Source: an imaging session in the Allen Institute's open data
# One picture, a film, or an empty screen: three ways to drive somatostatin cells in mouse visual cortex

Somatostatin (Sst) interneurons are often treated as one brake on the cortex, pressed harder as the visual input grows. In this mouse, the Sst cells of the upper visual cortex divided the work three ways. About a fifth answered just one of eight well-known pictures, and most of those ignored a film. Two fifths answered many pictures weakly and the film strongly. About one in seven did the reverse of a visual response: they grew active when the screen was empty, and on a blank screen most of them burst together across cortical areas as the pupil widened.

The three groups, called specialists, generalists and gap cells here, were recorded at the same time, sometimes side by side. The names describe behaviour in one session and are not established cell types.

## The circuit and the experiment

Other work shows that Sst cells collect excitation from nearby pyramidal neurons and inhibit those neurons' dendrites. Their input synapses start weak and strengthen during a burst of spikes (Pala and Petersen, 2015, in touch cortex), which suits them to reporting sustained local activity. They also inhibit, and are inhibited by, interneurons that contain vasoactive intestinal peptide (VIP). In primary visual cortex, VIP cells favour faint stimuli and Sst cells strong ones (Millman and colleagues, 2020).

The animal was a 137-day-old female from the Allen Institute's Visual Behavior project, carrying the calcium indicator GCaMP6f in cells of the Sst lineage. Seven planes, 109 to 225 micrometres deep, were imaged about 11 times a second. They yielded 66 cells, after four likely duplicates or contaminated signals were set aside: 30 in primary visual cortex (V1), and 12, 10 and 14 in the lateral (LM), anterolateral (AL) and anteromedial (AM) higher visual areas.

The mouse had been trained to lick when a picture changed and had seen these eight pictures in 19 earlier sessions. This was her first session of watching them passively, without reward. For an hour, a picture flashed for a quarter of a second every three quarters of a second. It changed 363 times, and 206 flashes were left out. Five minutes of grey screen came before and after, followed by ten repeats of a 30-second film. She ran for less than 1% of the picture hour but for 30% of the film.

Activity is given below as a percentage rise in fluorescence above a cell's resting level. Group values are medians.

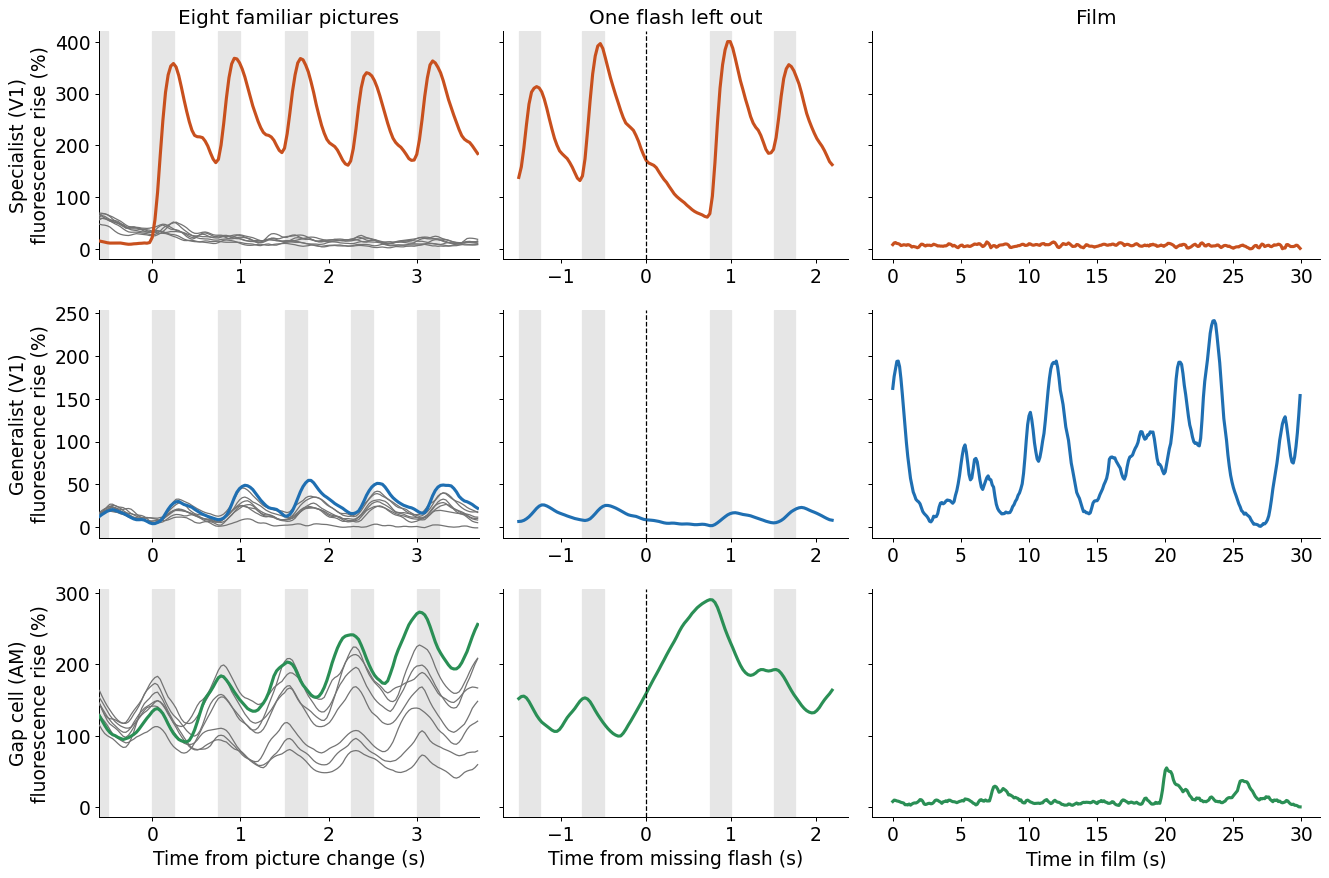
The figure shows the average activity of one clear example from each group. Grey bands mark flashes. On the left, the coloured line is the picture that left the cell most active and the thin lines are the other seven. In the middle, the dashed line marks the missing flash; the specialist is shown during runs of its own picture.

## Thirteen cells each answer a single picture

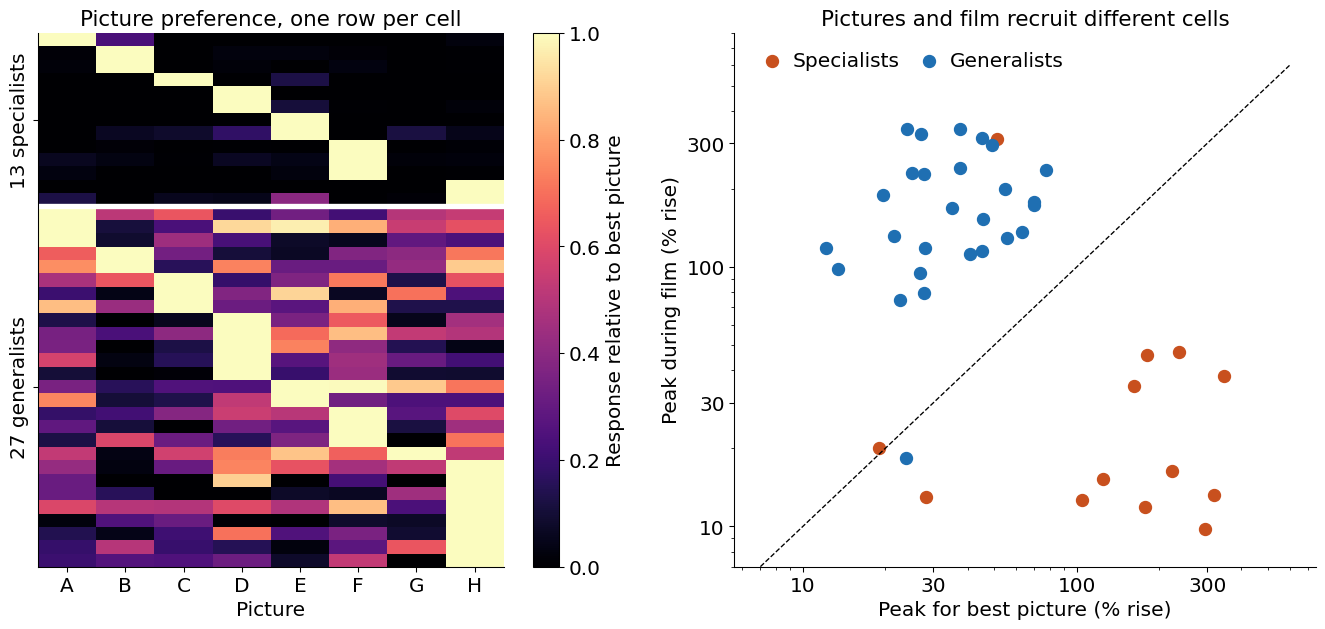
Flashes clearly excited 40 of the 66 cells. In 13 of them, the specialists, the other seven pictures gave on average less than a tenth of the response to the favourite, measured on trials not used to choose it. Twelve had no second picture that reached even a quarter of the first. The other 27 cells, the generalists, typically passed that mark for five pictures. The boundary is a convenience, and a few cells lay close to it.

The specialists were also the strongest responders. They peaked at 178% for their own picture, against 35% for a generalist's best, and ten of the 13 more than doubled their brightness. They appeared in V1, AL and AM, and between them covered seven of the eight pictures. Their selectivity did not come from correcting for the glow of surrounding tissue: without that correction, the other pictures still gave only about 3% of the best response.

Even this small sample of cells identified what was on the screen. On held-out flashes, the specialists' activity named the picture 75% of the time, the generalists' 83%, and all cells together 93%, where guessing gives 12.5%.

A cell that averaged all its excitatory neighbours should not be so selective. A specialist may instead depend on a small set of pyramidal cells that fire together for one picture, with strengthening synapses and a firing threshold magnifying that advantage. The indicator, which under-reports sparse firing, probably sharpens the contrast further.

## The film recruits different cells

The film reversed the ranking, as the right-hand panel above shows. Of the 27 generalists, 26 followed it reliably, meaning that their time course correlated above 0.3 between repeats. They peaked at 170%, about four times their response to their best picture. Only 2 of the 13 specialists followed it reliably. The specialists' typical film peak was 16%, close to the noise of a silent cell. Six further cells that barely responded to the pictures also followed the film.

The film played no part in defining the groups, which makes this an independent difference. Among cells that a flash raised by at least 20%, every generalist followed the film, but only 2 of 11 specialists did. Running does not explain it, because the generalists peaked at 197% during the first three repeats, when the mouse was mostly still. Nor had the specialists faded from view. Most had dimmed, but they still reached 129% for their pictures in the last ten minutes of flashes. One V1 specialist was a plain exception, rising by more than 300% at a single moment of the film.

The generalists behave as expected of cells that sum sustained activity from many neighbours, which a continuous moving scene would supply better than a brief flash. The specialists are more puzzling. They may have narrow preferences that this short film happened to miss. Or training may have tied them to particular pictures. Sst cells in layer 4 of V1 are known to become more active for a grating as it grows familiar over days (Hayden and colleagues, 2021). A learned, picture-specific inhibition is therefore an attractive guess, but this session had no unfamiliar pictures with which to test it.

## Ten cells climb in the gaps between pictures

When a flash was left out, activity fell reliably in 30 cells, as expected when a drive is removed. In ten others it rose reliably, by 5 to 145 percentage points compared with the same moment after an ordinary flash. The rise remained when the mouse was motionless, and in the surrounding tissue it was under 8 points.

These gap cells worked in opposite phase to the rest. Nine of the ten declined reliably after a picture appeared. They reached their low point about 0.4 seconds after its onset and then climbed until the next picture arrived. When none came they kept climbing, to about 1.8 times their usual peak, and turned down about 0.74 seconds later, as the flashes resumed.

It is tempting to call this a signal of violated expectation, but a simpler account fits much of it. In nine cells the climb was under way before the missing flash was due. Six were clearly more active during the long grey periods, when no flash was scheduled, than during the picture hour. They look like cells with a standing drive that visual input holds down, and the continuous film cut the whole group's activity to about a quarter of its level on the preceding grey screen. That cannot be the full story for the other four, including the example in the first figure. During a missing flash they overshot their grey-screen average two- to fourfold, which suggests a rebound from suppression or some contribution from expectation.

The surprise is to find this pattern in Sst-labelled cells. Suppression by familiar pictures and ramping through omissions are the published signature of VIP cells in this task (Garrett and colleagues, 2020). Sst cells that respond to gratings are reported to be almost exclusively excited by them (Bugeon and colleagues, 2022).

Gap cells lay mostly near the surface. They made up 9 of 33 cells in the three planes above 140 micrometres, and 1 of 33 in the four deeper planes. Five were in AM, four in V1 and one in LM. In V1, the plane at 111 micrometres held seven specialists, four gap cells and two generalists, while the plane only 50 micrometres below held two specialists, no gap cells and ten generalists. With so few planes, this is a hint of layering and no more.

## Gap cells burst together across areas as the pupil widens

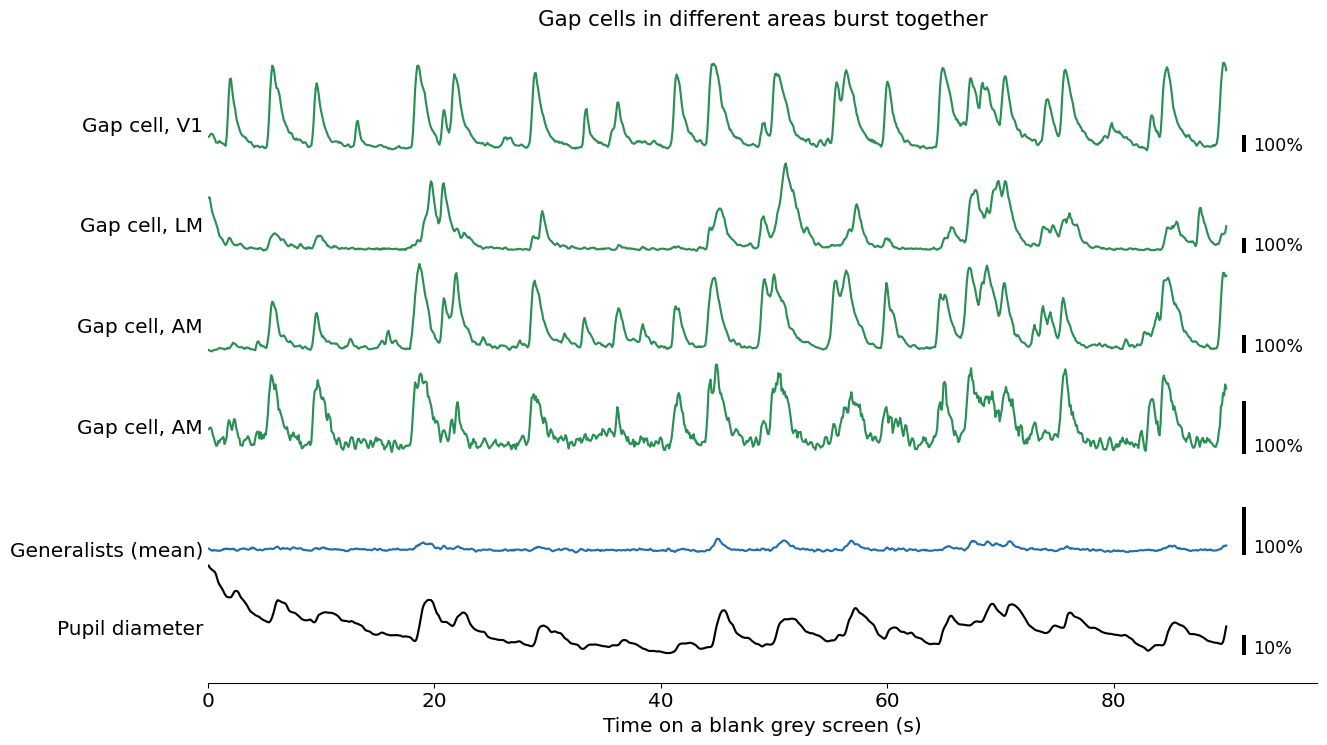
With nothing on the screen, specialists and generalists were nearly silent, but the gap cells were busy. The figure shows the four best synchronised. As a group they produced a burst every five to six seconds, each lasting about a second and a half.

The bursts were shared between areas, with seven of the ten cells joining in reliably in both grey periods. Pairs of gap cells in different areas had correlations of 0.26 in the first period and 0.14 in the second. Generalist pairs gave 0.02 and 0.05, and traces shifted in time gave less than 0.04. One V1 cell and one AM cell reached 0.80 in the first period and 0.47 in the second.

The bursts coincided with the pupil opening. The group's activity correlated with the rate of dilation at 0.60 and 0.47 in the two periods, against at most 0.16 for shifted traces, although the mouse was almost always still. The generalists' small fluctuations followed dilation more weakly, at 0.34, and the specialists' hardly at all. Allowing for pupil, eye position, running and movement of the brain lowered the correlations between gap cells to 0.15 and 0.11, so those measures account for only part of what they shared.

A widely broadcast arousal input is the likely source. Noradrenaline is one candidate, since its axons in cortex track rapid dilations (Reimer and colleagues, 2016). Acetylcholine is another, since inhibitory subtypes that fire more during arousal express more of its excitatory receptors (Bugeon and colleagues, 2022). No transmitter was measured here.

What holds the gap cells down during vision is less clear. The generalists are obvious suspects. Eleven of the twelve V1 generalists responded least to the same picture, and two of the four V1 gap cells were clearly most active during that picture. One of those two also rose by about 500% at the moment of the film when the generalists were quietest. Over the whole film the groups correlated at about −0.4, though this fell just short of statistical reliability. Against a direct link, a flash that drove a generalist unusually hard did not leave a gap cell unusually quiet: pairs correlated from flash to flash at only about 0.03. The groups may simply receive opposite effects from the same visual input.

## Arousal lifts gap cells most

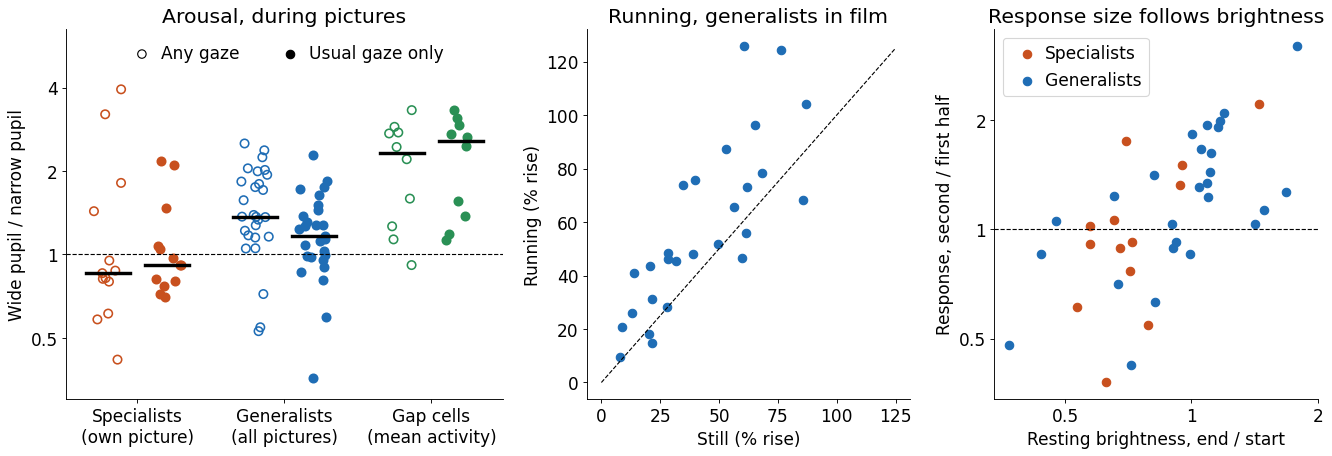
Each dot in this figure is a cell. The left panel compares the thirds of the picture hour with the widest and narrowest pupil, leaving out running. A wide pupil often came with a shift of gaze, which moves the picture across receptive fields, so the filled dots use only moments when the eye was near its usual position.

With a wide pupil, gap cells were 2.3 times as active, and the increase was individually reliable in eight of ten. It was just as large at the usual gaze. Generalists' flash responses were 1.4 times as large, but only 1.2 times at the usual gaze, where seven of 27 increased reliably and three decreased. Part of their apparent gain may therefore come from eye movements.

Specialists showed no common gain. Their typical ratio was 0.86, and only three increased reliably. Where the eye pointed seemed to matter more. When it moved well to one side, eight of the 13 more than doubled or halved their activity for their picture, yet all kept the same favourite. That would fit cells driven by a local feature within one picture.

Running could be tested only during the film, in about 90 seconds of locomotion. At matched moments of the film, generalists were 1.4 times as active when the mouse ran (middle panel). Individual cells ranged from 0.7 to 2.9 times; eleven increased reliably and none decreased reliably. Gap cells rose by a similar factor from their low film level, and the mostly silent specialists did not change consistently. Running came with a wide pupil and shifts of gaze that cannot be separated from it here.

These results agree with reports that locomotion raises Sst activity during visual stimulation (Pakan and colleagues, 2016). They do not fit the simplest scheme, in which arousal makes VIP cells switch Sst cells off. Arousal seems to have changed the mixture of inhibition, adding much to the blank-screen component, a little to the broad one and nothing consistent to the picture-specific one.

## Responses are prompt, and generalists build before they fade

Specialists reached half of their rise about 110 milliseconds after their picture appeared, and generalists about 130, a difference too small to trust. Each cell's timing was repeatable between separate sets of trials, but there was no orderly progression from V1 to the higher areas. V1 gave 130 milliseconds, LM and AL 100, and AM 140. Small differences would be hard to see with frames 94 milliseconds apart. One AM specialist stood apart at 300 milliseconds, rising mainly just after its picture vanished, so even an apparent response to disappearance could be specific to one picture.

A change of picture, the event that had earned rewards in training, brought no surge from the generalists. Averaged over pictures, their response to the first flash was 79% of that to the next three, and it was smaller in 21 of 27 cells. The second flash was the most effective. By the tenth to twelfth, responses had slipped to 73% of the early level, declining in 26 cells. The initial shortfall was not evident for each cell's best picture alone.

Specialists reached essentially their full level on the first flash and held 95% of it on the tenth. Later flashes added less because calcium from the previous one remained, so constant firing cannot be assumed.

The generalists' pattern suggests a brief build-up, of drive or of calcium, followed by slower adaptation of their inputs. A new picture drew at least as much from them as the last flash of the old one, so there is no sign that broad inhibition drops to let a change stand out.

## Preferences hold while response sizes drift

All 13 specialists and 21 of the 27 generalists kept the same favourite picture in both halves of the hour. Chance would give about six of the 40. The full eight-picture profiles correlated between halves at above 0.99 for specialists and 0.90 for generalists. The population code learned from the first half still identified 87% of flashes in the second.

Response size was much less steady. In 17 of the 40 cells it changed by more than a factor of 1.5, some up and some down. This could be mistaken for plasticity, but it followed changes in each cell's resting brightness, with a rank correlation of 0.68 (right panel above). Slow movement of cells into or out of focus is the most economical explanation, though real changes in background firing could contribute. The stable preferences suggest that the inputs that define each cell's selectivity changed little during an hour without reward.

## What this says about Sst inhibition

In this mouse, the source of Sst activity depended on the scene. A familiar picture engaged a few cells strongly and many weakly. A film engaged the many strongly and left most of the few silent. An empty screen left a third set active, following arousal across areas. Sixteen of the 66 cells fell outside these groups, including the six driven mainly by the film. An average over all Sst cells would have hidden each of these exchanges.

Two cautions limit the conclusion. Cells are found in such recordings largely by being active, so the fractions are not a census, and a cell that ignored the pictures was more likely to be included if something else excited it. That bias cannot explain why so few cells responded strongly to both pictures and film. The genetic label is also imperfect. It marks some fast-spiking, parvalbumin-containing interneurons, about 3% of labelled cells in upper V1 and 6 to 10% in other areas and layers (Hu and colleagues, 2013). Specialists or gap cells could therefore include cells of another class. Identifying them molecularly, and following the specialists from a picture's first showing, would tell whether this division of labour is built in or learned.

